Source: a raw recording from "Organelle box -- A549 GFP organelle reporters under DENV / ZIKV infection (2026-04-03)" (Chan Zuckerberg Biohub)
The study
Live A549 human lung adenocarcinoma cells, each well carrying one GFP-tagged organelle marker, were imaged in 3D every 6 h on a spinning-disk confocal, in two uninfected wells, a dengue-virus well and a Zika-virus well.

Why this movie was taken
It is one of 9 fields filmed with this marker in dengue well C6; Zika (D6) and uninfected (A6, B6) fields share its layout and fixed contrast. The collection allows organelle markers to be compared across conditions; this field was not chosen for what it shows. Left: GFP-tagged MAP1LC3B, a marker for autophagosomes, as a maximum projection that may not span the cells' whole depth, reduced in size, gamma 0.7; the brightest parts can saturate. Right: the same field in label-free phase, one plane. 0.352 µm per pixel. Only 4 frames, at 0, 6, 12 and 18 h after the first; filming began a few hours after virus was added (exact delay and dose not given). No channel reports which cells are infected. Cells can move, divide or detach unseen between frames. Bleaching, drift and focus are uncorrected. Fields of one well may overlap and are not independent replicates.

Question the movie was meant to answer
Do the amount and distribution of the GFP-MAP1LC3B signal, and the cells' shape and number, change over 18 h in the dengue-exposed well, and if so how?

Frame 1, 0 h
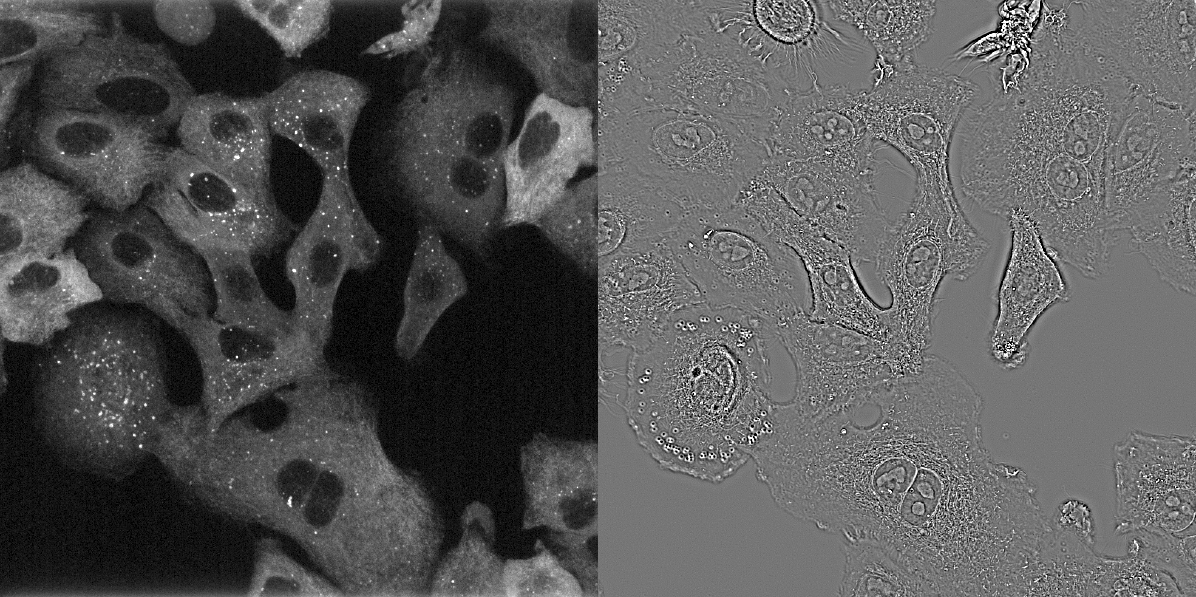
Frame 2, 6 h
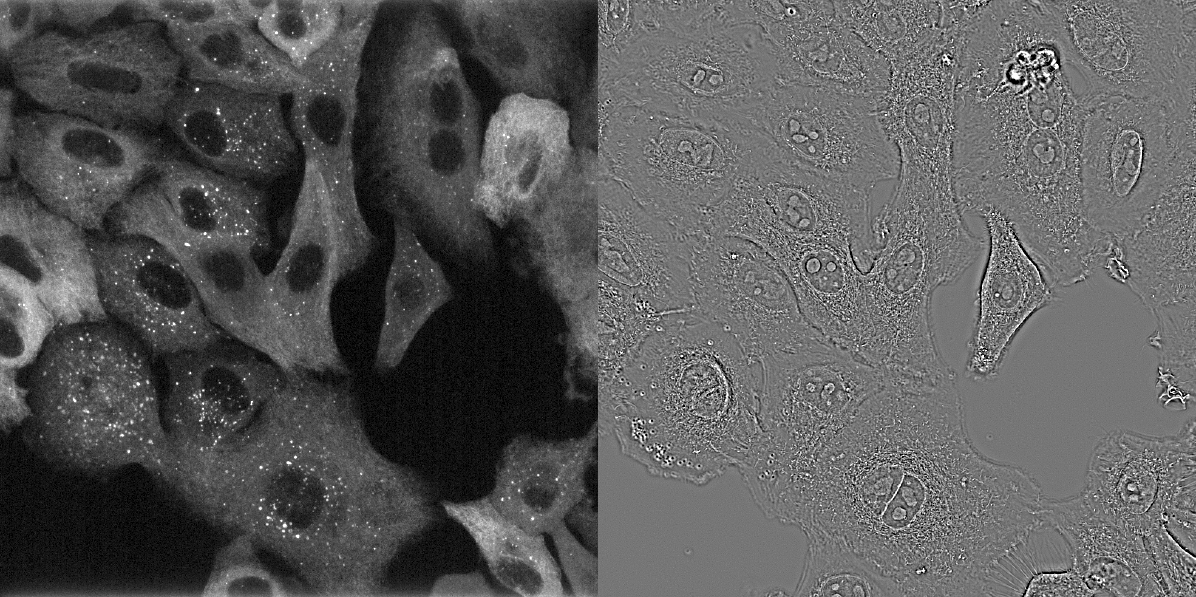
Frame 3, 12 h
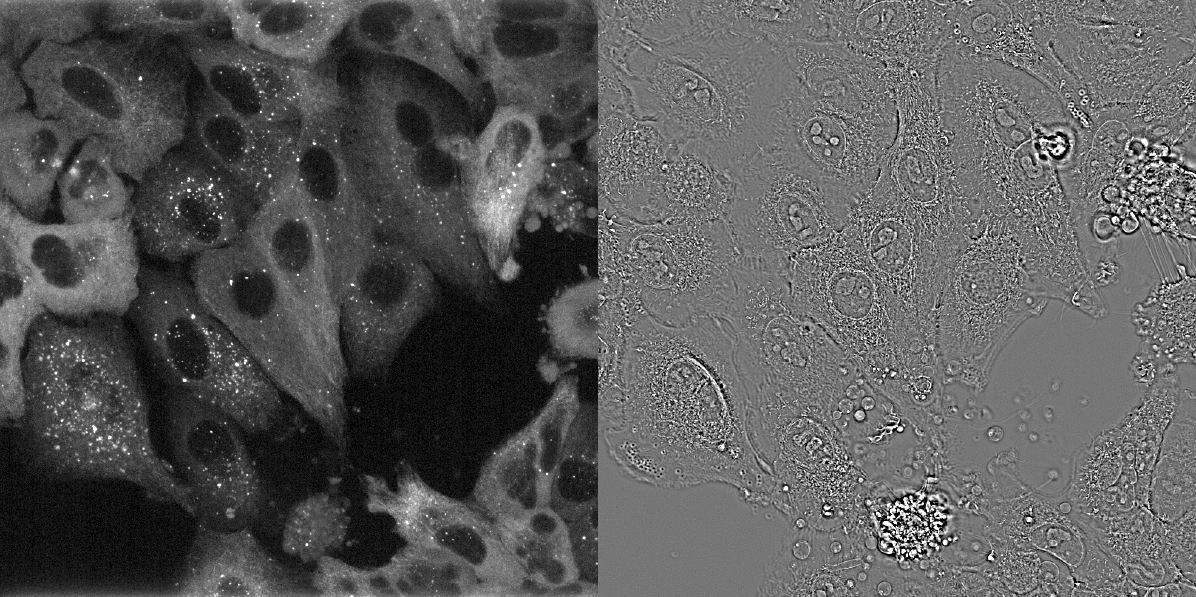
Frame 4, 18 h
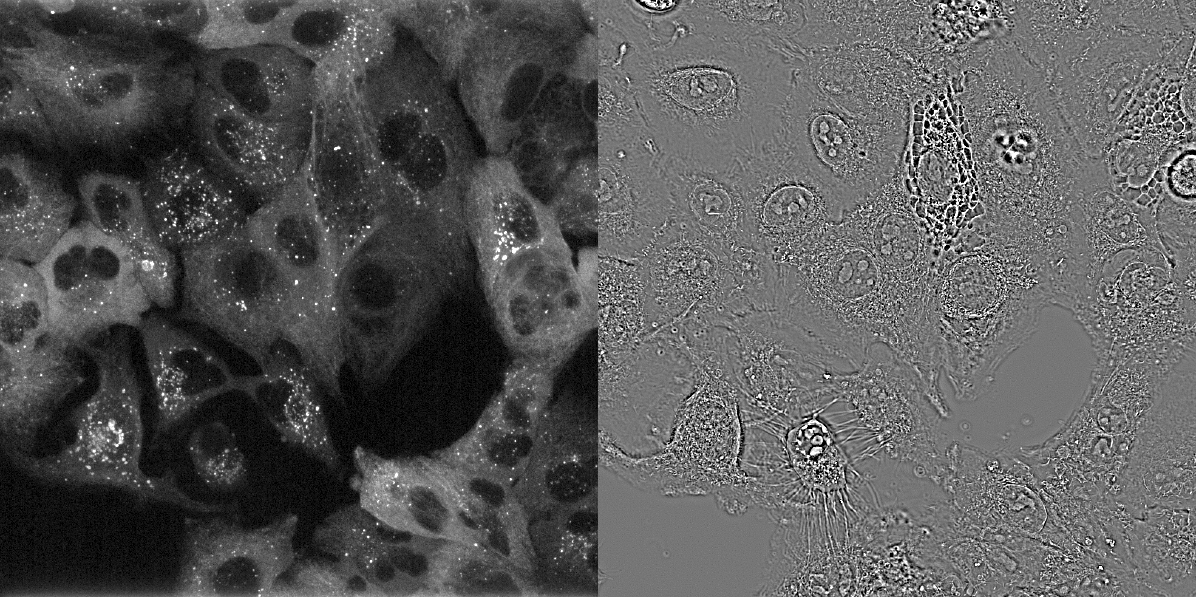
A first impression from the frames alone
A rounded, blebbing cell is followed by a spread-out round body with several nucleus-sized dark compartments. At 12 h a rounded cell with surface blebs lies at the gap edge. At 18 h a smooth, round profile lies next to, or partly enclosed by, the strongly expressing cell and holds several LC3B-poor compartments of unequal size instead of one nuclear shadow. If these are the same cell, the blebbing may have been mitotic rather than apoptotic, with the division failing or slipping and leaving a multi-micronucleated cell. A second possibility is cell-in-cell invasion (entosis), because the strongly expressing cell appears to wrap the round profile and LC3 is known to be recruited to entotic vacuoles. A third is large vacuoles. The earlier notes suggest only respreading and do not explain the compartments. Identity across the 6 h gap is inferred.

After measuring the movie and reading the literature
Patchy round cell beside bright cell, origin unproven
At 18 h a round cell profile with about four dark, nucleus-like patches lies against a bright cell; whether it came from the blebbing cell seen 6 h earlier cannot be told, and cells with several such patches also occur in uninfected wells.

What cannot be tested comes first. There is no DNA label, membrane label, z-stack or closer sampling here, so whether the 12 h and 18 h cells are the same, whether the dark patches are nuclei, and whether one cell encloses the other remain open. A test meant to separate the 12 h cell from mitotic cells did not do so: its darkest patch is 0.43 of reference, against 0.52 for a metaphase plate.

What is seen: at 12 h a rounded, blebbing cell, cut by the right frame edge, has a broad dark central area with puncta. At 18 h one lumpy profile of similar size lies against the bright cell and contains four clear compartments about 5-10 µm across, although a looser threshold merges most of them. A smooth, dimmer crescent lies between them and the bright cell's nucleus. The profile is not demonstrably enclosed.

The boldest claim kept is that several-compartment cells do not need virus. At 18 h, by eye and unblinded, they are present in 5 of 5 other movies and 2 of 2 uninfected ones: about 3 in one uninfected field and only 1, possibly a single lobed nucleus, in the other. The Zika field had at least 4. That leaves open a virus effect on frequency, and the automatic counter failed its control. Earlier uninfected examples were withdrawn because neighbouring cells may supply the compartments.

On mitosis, only shape argues against it: the 12 h dark area is broader than the one metaphase plate measured and carries puncta. One metaphase cell and one late pair are a small comparison, and division after 12 h would be missed.

On cell-in-cell invasion, the crescent could be a vacuole space, and bright puncta sit at the border. But there is no LC3 rim, and a lamella could look the same. Vacuoles remain possible because clear nucleoli are absent and the target's compartments are shallower than those in uninfected comparison cells.

I favour, at about 55%, a separate cell with a lobed or multiple nucleus abutting or overlapping its bright neighbour. A maximum projection can make two overlapping cells look like one, so the appearance may be partly a projection effect.

No paper accompanies the record. The nearest paper opened, PMC5505699, shows mitosis-driven entosis with LC3 recruitment and multinucleated hosts. PMC6199859 finds polynucleated A549 cells after drug but not in untreated cultures, which sits uneasily with calling the class ordinary. What is left as new is a single unproven instance. The archive's z-stack and virtual nucleus and membrane channels would settle the boundary; continuous imaging would settle identity.

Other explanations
1. Vacuoles in a stressed cell, about 15%. For: coarse phase texture, no clear nucleoli, smooth crescent, shallower dips. Against: sizes match nuclear lobes elsewhere.
2. Cell-in-cell invasion (entosis), about 14%. For: crescent could be a vacuole space; bright cell flanks the profile; LC3-bright puncta at its upper-left border. Against: no continuous LC3 rim or closed boundary; the puncta lie beside the bright cell's own nucleus. Other cell-in-cell-like images, one in DENV_4 (near 500,510) and one in ZIKV_4 (near 485,450), both 18 h, were not followed up; a gap or overlap is not excluded.
3. Failed or slipped mitosis, about 12%. For: rounding, blebs, fibres, similar size; the disc test does not exclude it. Against, by shape only: the 12 h dark area is broad with puncta (42 µm2 visible, against 21 in a metaphase cell with a narrow plate); two other rounded cells, mitotic status unproven, are nearly even (0.87, 0.78). Comparison is with one metaphase cell and one late pair; the pair's value (0.12) fell outside the cell and is invalid. Division after 12 h would be unseen.
4. Virus-driven fusion, about 4%. The class occurs without virus; no infection label. But by eye the Zika field had the most multi-compartment cells (at least 4), so a virus effect on frequency is not excluded.

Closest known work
Nearest: PMC5505699 (opened in passages), mitosis-driven entosis in adherent human epithelial cells, LC3 transiently recruited to vacuoles, MCF7 entotic hosts more often multinucleated. Same: adherent epithelial cells, rounding, engulfment, multinucleation. Differs: followed in time with DNA and membrane stains, no virus; there the multinucleated cell is the host. What is left as new here is only a possible instance in a dengue-exposed A549 well, unproven.
PMC6199859 (opened in passages): staurosporine gives polynucleated giant A549 cells, a significant fraction in treated but not untreated cultures. Same: A549, several nuclei. Differs: drug-induced; it does not support multinucleation being common in untreated A549, and my cells have no DNA stain.
PMC5180086 (opened in passages): Zika raises abnormal mitoses and micronuclei in neural progenitors; differs in virus, cell type and DNA label.
PMC10476378 (opened in passages): one DENV3 isolate causes syncytia in U251 and C6/36, CPE in U251 from 3 days; differs in cells and timing.
PMC13672370 (abstract opening only): mitotic slippage gives deformed nuclei.
PMC7563411, PMC10907354 (abstract openings only): entotic host nucleus crescent-shaped; here oval.
PMC3223412: not in the open collection, not used.

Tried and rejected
Automated dark-cluster counting failed its positive control: it outlined gaps and caught only fragments of the target. Its 18 h counts of clusters of three or more (DENV_2 16, DENV_1 17, DENV_4 16, ZIKV_4 16, uninfected 9 and 21) support no rate comparison.
By-eye count at 18 h, unblinded, one reader, one field each, clear cases only: uninfected1_6 about 3, uninfected2_6 1, DENV_4 1, DENV_1 about 3, ZIKV_4 at least 4. No frequency claim follows.
Earlier-time uninfected examples (uninfected1_6 0 h, uninfected2_6 6 h) were withdrawn from the multi-compartment count: they may be lobed nuclei of several adjoining cells.
Dark-centre test: did not separate mitotic from the target; interphase reading weakened and mitosis raised from 8% to 12%.
Polar profile: no complete ring. Whole-frame registration: too poor to link cells. GFP level (0.30-0.34 against about 0.26-0.31) is compatible with identity but not specific. DENV_1 blobs were taken at 6 h and merged; not used.
Projection: a maximum projection can stack two cells into one apparent cell and fill in dark nuclei; resizing, gamma and fixed contrast soften edges; 6 h sampling cannot show the sequence. The apparent single multi-compartment or enclosed cell could arise that way.

